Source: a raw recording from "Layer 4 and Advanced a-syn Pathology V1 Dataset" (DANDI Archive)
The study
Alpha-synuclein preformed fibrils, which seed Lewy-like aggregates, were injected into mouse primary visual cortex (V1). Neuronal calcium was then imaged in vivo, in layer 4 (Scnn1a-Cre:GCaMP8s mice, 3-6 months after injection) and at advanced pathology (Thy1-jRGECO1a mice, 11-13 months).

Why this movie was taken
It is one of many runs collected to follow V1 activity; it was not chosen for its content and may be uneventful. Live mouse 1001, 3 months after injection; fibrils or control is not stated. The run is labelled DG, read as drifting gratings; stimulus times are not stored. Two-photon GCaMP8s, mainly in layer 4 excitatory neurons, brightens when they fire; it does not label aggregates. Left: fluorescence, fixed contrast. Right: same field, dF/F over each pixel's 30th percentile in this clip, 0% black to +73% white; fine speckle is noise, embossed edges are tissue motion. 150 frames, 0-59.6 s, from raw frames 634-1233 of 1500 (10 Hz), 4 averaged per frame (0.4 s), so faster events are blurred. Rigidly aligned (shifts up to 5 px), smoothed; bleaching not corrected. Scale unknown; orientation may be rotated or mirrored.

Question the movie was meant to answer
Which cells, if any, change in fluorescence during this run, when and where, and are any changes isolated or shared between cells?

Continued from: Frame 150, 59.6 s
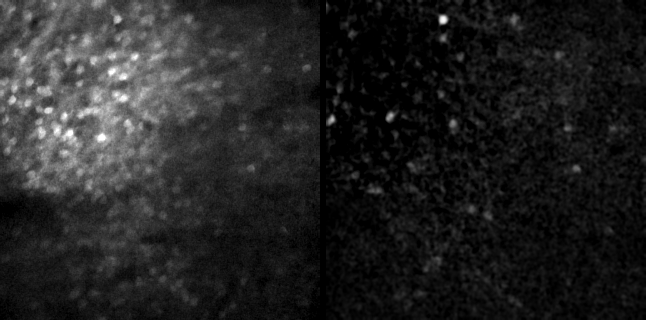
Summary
Layer 4 excitatory neurons in V1 receive thalamic and local input. When they fire, calcium enters and GCaMP8s brightens, then dims as calcium is cleared. Here, strong activity passes among single neurons and small local groups while most labelled somata stay near baseline. A lower-margin neuron is strong at 0 s, an upper neuron at 1.6-3.6 s, and an outer-edge cell with its neighbour at 11.2 s. That edge cell recurs at 15.2 s and 29.6-31.6 s. A midway cell, bright at 3-9 s, leads a local group from 34.8 s; its neighbours fade by 41.6 s, but it stays active until about 45.6 s. Two adjacent upper neurons take turns at 33-34 s and again from 48.8 s, and another upper neuron is at the ceiling from 56.0 s, then wanes slowly to 59.6 s.

A diffuse signal rises and falls by about 10-15% across the whole tissue, typically every 2 s (0.8-3.2 s) without a fixed period. It is probably mainly calcium in dendrites and axons: resting somata rise and fall by the same amount of light as their surroundings and keep their contrast, unlike in lost light or defocus. In layer 2/3 of mouse V1, neuropil signals likewise fluctuate together over at least 200 µm (PMC5519560). Movement dominates only around 50-51 s.

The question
The movie answers much of it. Some neurons clearly change: the lower-margin cell at 0 s, the outer-edge pair at 11.2 s, the midway group at 36.0-37.6 s, and the upper neuron from 56.0 s. About 65 cells were strongly active at least once, but typically two at a time and never more than nine. After their surroundings are subtracted, pairs of these cells are almost uncorrelated on average (about 0.03), and so are cells and the diffuse signal. Most somatic changes are thus private or shared by a few neighbours, which often separate later, as at 34.4 s.

Field-wide rises (5.2, 28.0, 39.6 s) and troughs (14.4, 38.0-38.4 s) are shared, most likely by neuropil. Without stimulus times, visual responses cannot be separated from spontaneous ones; a spontaneous run from the same mouse, three months later, shows rises at a similar spacing, so gratings need not cause them. Fibril effects cannot be judged.

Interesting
1. The midway leading cell stays active for about 9 s (36.0-45.6 s), far beyond GCaMP8s decay (in V1, half-decays up to 0.67 s; PMC10060165), dipping to about +43% at 38.4 and 42.4-43.2 s with the shared troughs. Repeated firing under a drive partly shared with the neuropil is likely. Abnormal excitability is possible, since cortical neurons were more active in another fibril-seeded mouse model (PMC8643497), but nothing here shows it. I am fairly confident the activity is sustained, not why. Repeated gratings with logged times, or targeted electrical recording, would test this, with control mice and aggregate staining.

2. The same two close upper-patch neurons take turns twice (32.8-34.4 and 48.8-53.2 s), and another pair does so at 54.0-57.6 s. Different tuning or local inhibition could separate them. I am moderately confident, because movement exaggerated one switch. Tuning maps, traces across many trials and interneuron silencing would help.

3. The diffuse signal often returns in sparse tissue before the upper patch (26.8-27.6, 34.0-34.4, 59.6 s), but not after every trough, and other runs do not show it consistently. Staggered neuropil recruitment is possible, but confidence in a travelling wave is low. Fast volumetric imaging with a calcium-independent structural marker, plus running and pupil tracking, could test it.

